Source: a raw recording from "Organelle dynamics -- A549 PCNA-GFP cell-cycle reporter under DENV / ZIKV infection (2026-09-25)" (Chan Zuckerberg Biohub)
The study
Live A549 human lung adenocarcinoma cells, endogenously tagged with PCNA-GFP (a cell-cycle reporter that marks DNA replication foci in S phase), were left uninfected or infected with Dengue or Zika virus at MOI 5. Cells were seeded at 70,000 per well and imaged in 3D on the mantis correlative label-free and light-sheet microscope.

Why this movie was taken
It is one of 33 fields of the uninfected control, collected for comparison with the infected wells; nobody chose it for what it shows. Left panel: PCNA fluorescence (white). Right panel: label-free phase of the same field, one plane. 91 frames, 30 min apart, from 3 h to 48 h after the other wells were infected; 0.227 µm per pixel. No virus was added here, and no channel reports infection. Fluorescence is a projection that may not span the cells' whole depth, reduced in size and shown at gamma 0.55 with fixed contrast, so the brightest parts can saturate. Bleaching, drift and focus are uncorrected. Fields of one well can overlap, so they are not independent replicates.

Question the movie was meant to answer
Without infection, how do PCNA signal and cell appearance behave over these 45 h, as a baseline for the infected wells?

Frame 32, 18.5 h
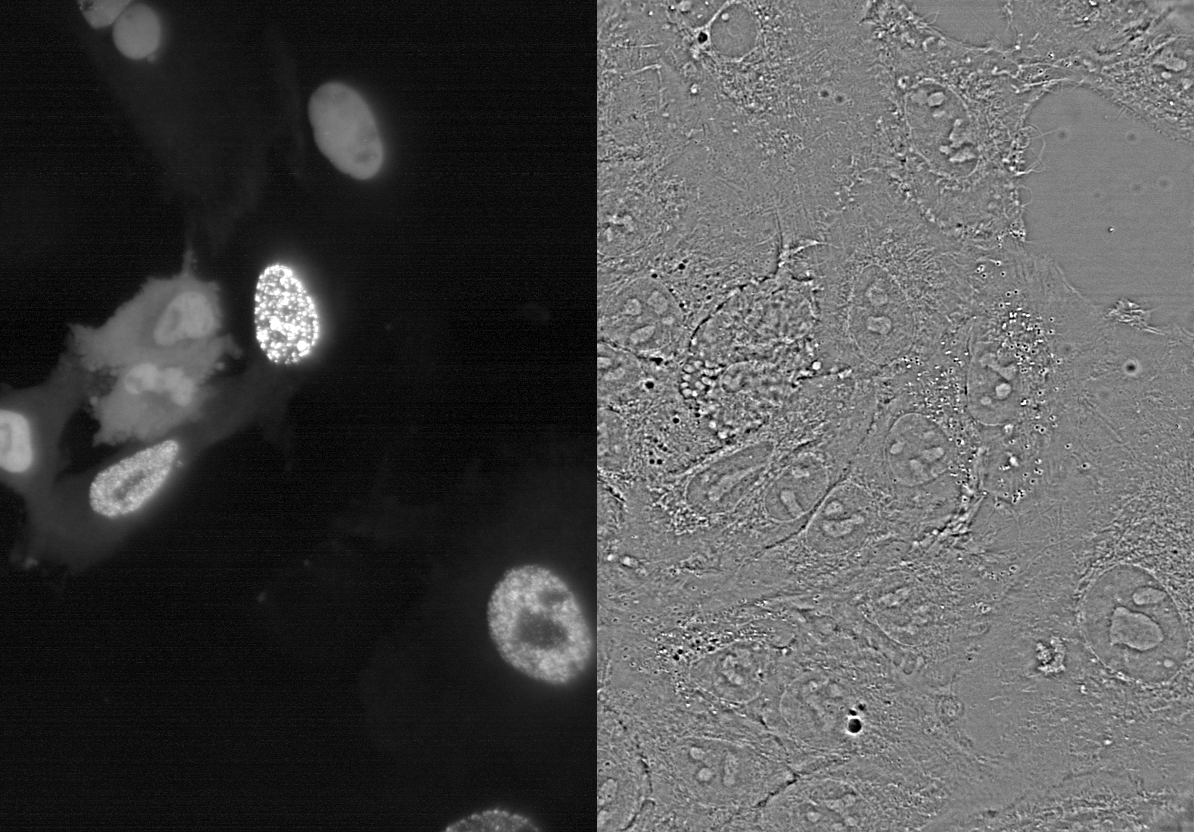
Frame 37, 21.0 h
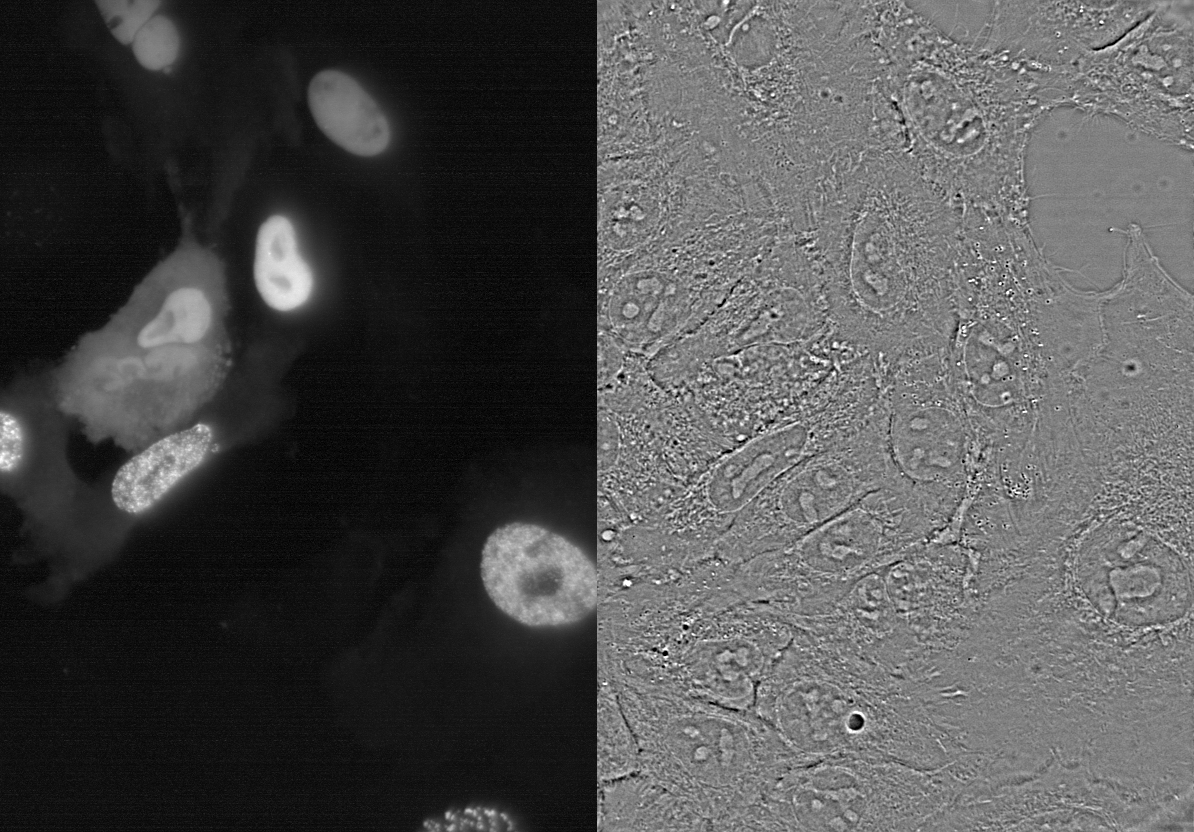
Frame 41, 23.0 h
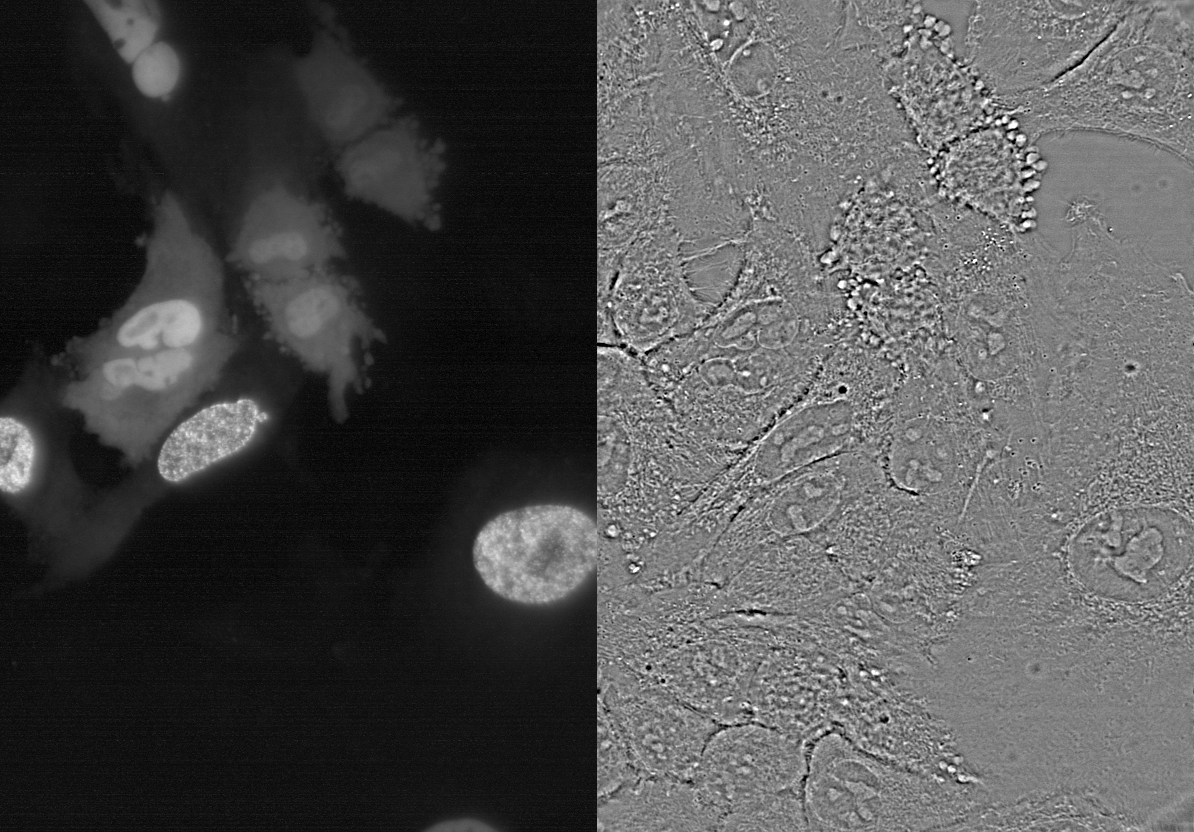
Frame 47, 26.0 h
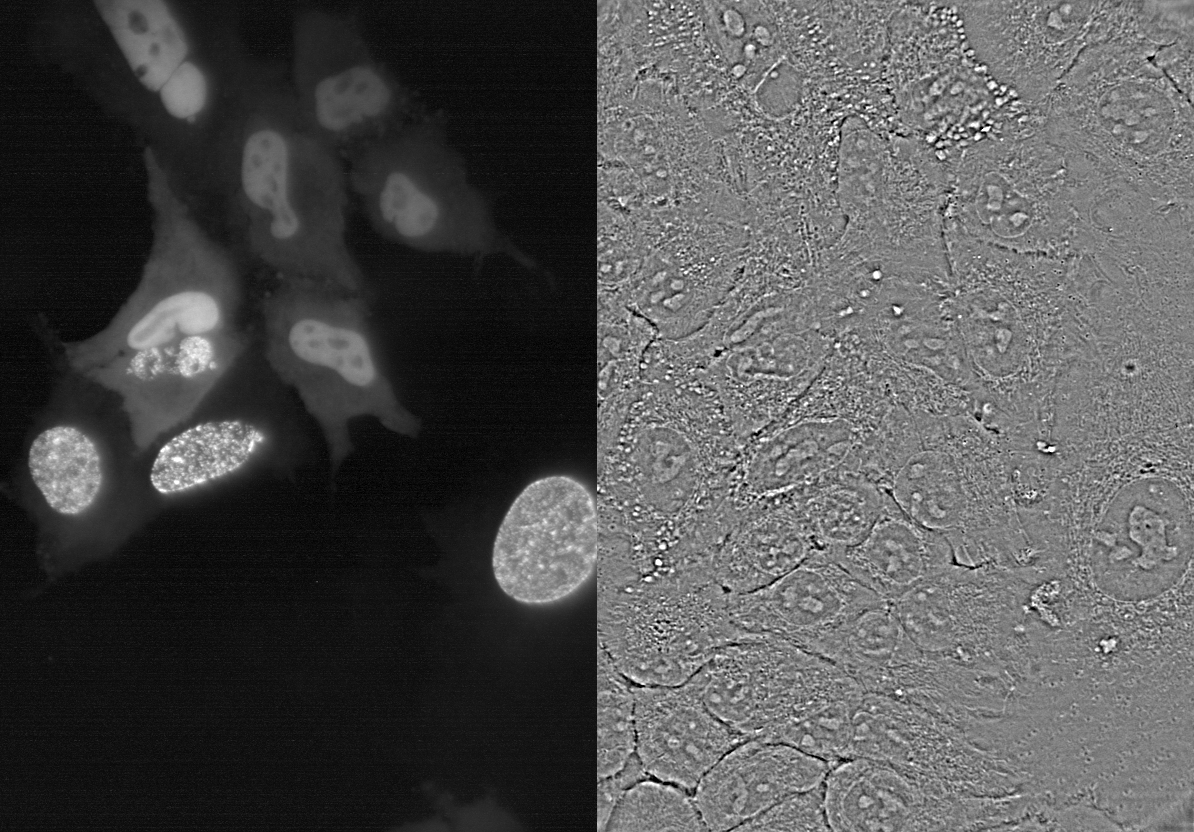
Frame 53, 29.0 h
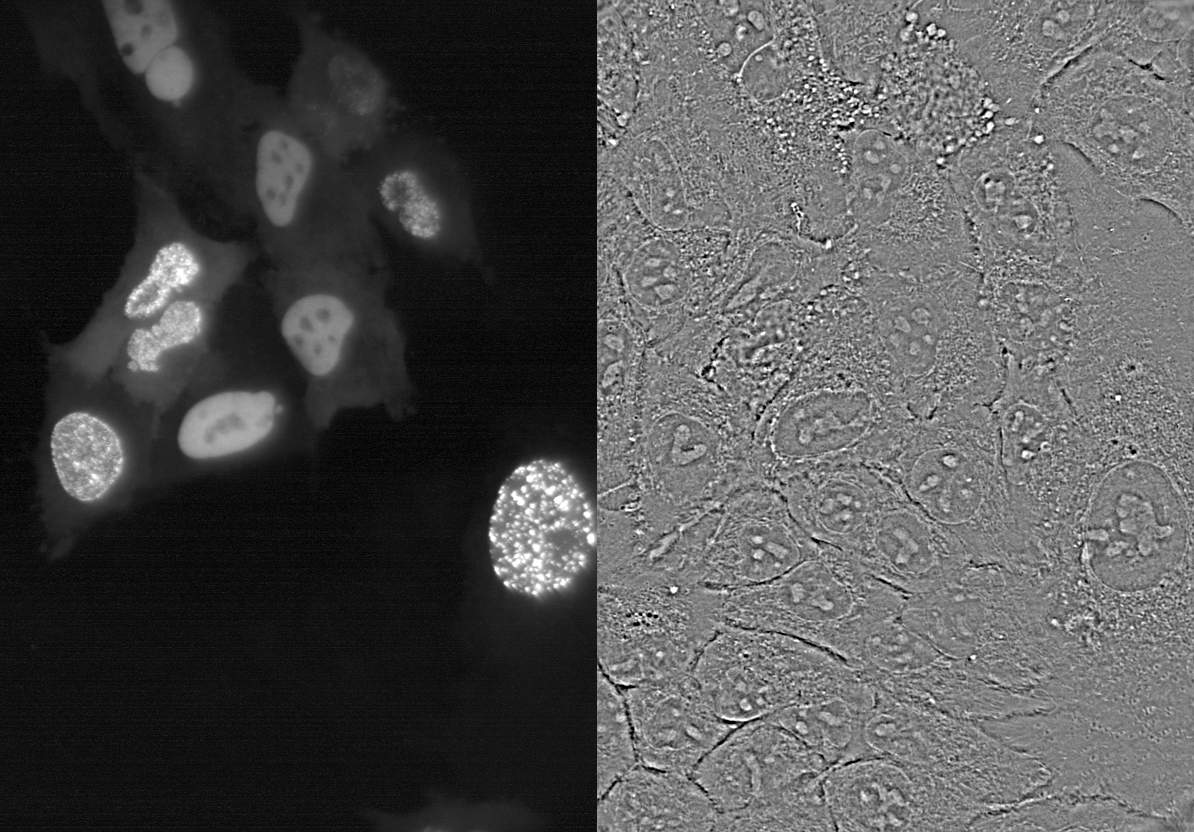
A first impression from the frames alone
A lobed daughter with repeated PCNA leakage replicates and enters mitosis before its intact sister. Frames: after two losses of nuclear contrast, this nucleus keeps foci from 25.0 to about 40.5 h, is smooth at 41.0 h and forms a mitotic sphere by 43.0 h. The sister starts at 28.0 h and is round by 45.0 h. Knowledge: rupture and missegregation can cause DNA damage and checkpoint delay. Inference: this p53-competent line may tolerate transient rupture with little delay, with G2 lasting only about 2 h. The sister provides an internal comparison. Segregation accuracy and DNA damage are unknown.

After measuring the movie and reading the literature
A lobed, apparently leaky nucleus still divides
One misshapen cancer-cell nucleus that twice appeared to leak a replication protein still copied its DNA and divided, but its two-hour lead over its sister means little, because an undamaged sister pair in another movie divided about as far apart.

Rupture, DNA damage and p53 function cannot be tested here: there is no reporter for any of them, and the fluorescence is a gamma-scaled projection that could itself dim a thin lobed nucleus. What can be checked is timing and brightness.

A cell divides at 17.5-18.0 h; one daughter forms a chain of lobes. At 21.0 and 24.5 h this nucleus dims in one 30-min step (-27%, -16%) while its sister does not. Transient leakage is the best reading, but the evidence is mixed: cytoplasm brightened at the second fade and not clearly at the first, and a 10% change occurs without any visible fade. A second daughter in the field, born at 23.0 h, fades to cytoplasmic level at 28.0-29.0 h.

The first reader's timeline holds. The lobed nucleus has foci from 24.5-25.0 to 40.5 h and rounds at 43.0 h; the sister starts at 27.5-28.0 h and rounds at 45.0 h. Separate spheres in phase and persistent shape argue against a binucleate cell or a swap.

The sister comparison cannot carry the inference. The lead arises in G1; S and G2 are similar. In four intact pairs whose birth was seen, S entry differed by about 0.5 h (field 0080), about 2 h (field 0138, 1 h sampling), about 3 h (main, born 31.0 h) and more than 15 h (main, born 23.0 h): 2 of 4 match or exceed this pair. The 0080 pair also entered mitosis about 2 h apart. The order reverses in the second leaking daughter, which entered S 1.5 h after its intact sister and finished about 4 h later. A PCNA reporter study reports differing G1 lengths in most sister pairs (PMC5464964).

So the count is small: 2 of 2 fading nuclei completed S phase and 1 of 2 was seen to enter mitosis; the other had only just finished S when the movie ended. This shows that apparent leakage need not stop the cycle in this field. It does not show tolerance in the line, and a delay of a few hours remains possible. Misshapen newborn nuclei forming PCNA foci is already reported (PMC8035210).

Foci followed a fade within about 2 h in both nuclei, but clear depletion between foci was seen in one only, and a second measurement did not support it. That is a lead, not a result. No fading was noticed in four other control movies of the same well, mostly at 1 h sampling that could miss it. An NLS reporter with 5-min stacks would decide.

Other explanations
1. Projection or focus of a thin lobed nucleus (0.2). For: projection may miss depth; cytoplasm did not rise at the first fade. Against: sister did not fade; cytoplasm rose at the second; second nucleus fell to cytoplasm level.
2. Second fade is PCNA loading at S entry (0.2 for that event). For: coincidence; one intact control's 20th percentile also fell 12% (137 -> 120, 27.0-28.5 h), near the lobed nucleus's 18% (393 -> 321). Against: control means rose at S entry (152 -> 181; 315 -> 379), whereas the lobed mean fell.
3. Leakage speeds S entry (0.05). For: 3 h lead. Against: the other leaking daughter entered S 1.5 h after its intact sister and finished about 4 h later: 1 of 2 each way.
4. Leakage delays the cycle modestly (0.15). For: that second nucleus lagged. Not testable with two pairs.
5. Identity swap (0.05) or binucleate cell (0.05). Against: persistent notch and tail; separate mitotic spheres 2 h apart.

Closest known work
Nearest opened: PMC8035210. Newborn cells with misshapen nuclei or micronuclei can form PCNA foci while multinucleated ones do not; with intact p53, the misshapen ones from MPS1 or Aurora-B inhibition show a weaker G1 arrest. Same: atypical newborn nuclei, PCNA. Differs: drug-induced, RPE1; leakage not followed in the passages read.
PMC5464964 (opened): 68% of sister pairs differed in cyclin D1 kinetics and G1 length; no rupture.
PMC8928808 (opened): curvature dilutes lamin B in A549; link to rupture.
PMC10329659 (opened): cell cycle and envelope repair in glioblastoma; A549 in a Transwell test.
PMC4962089 (opened, one unrelated passage; abstract): repeated spontaneous ruptures, lamin A/C-deficient cells.
PMC8657813 (abstract only): transient interphase rupture.
Tried by id but not open: PMC3337167, PMC4833568, PMC6232975; Cho 2019 not opened.
Left as new: one lineage followed from lobed birth through fades, S phase and mitosis beside its sister.

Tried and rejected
Multi-Otsu segmentation merged the touching nuclei; hand discs were used, with overlays. Otsu windows in a check mixed objects for the 39.5 h cell and for some frames of the upper pair; values that count against the reading are reported. Signal conservation could not be closed because sister cytoplasms overlap.
Withdrawn from my first version: "intact nuclei show no dip" (one dipped 12% in the 20th percentile); "foci before recovery in both" (clear in one); field 0045 as proven sisters (already separate at 3 h, division not seen; S entry 25.5 v 29.0 h).

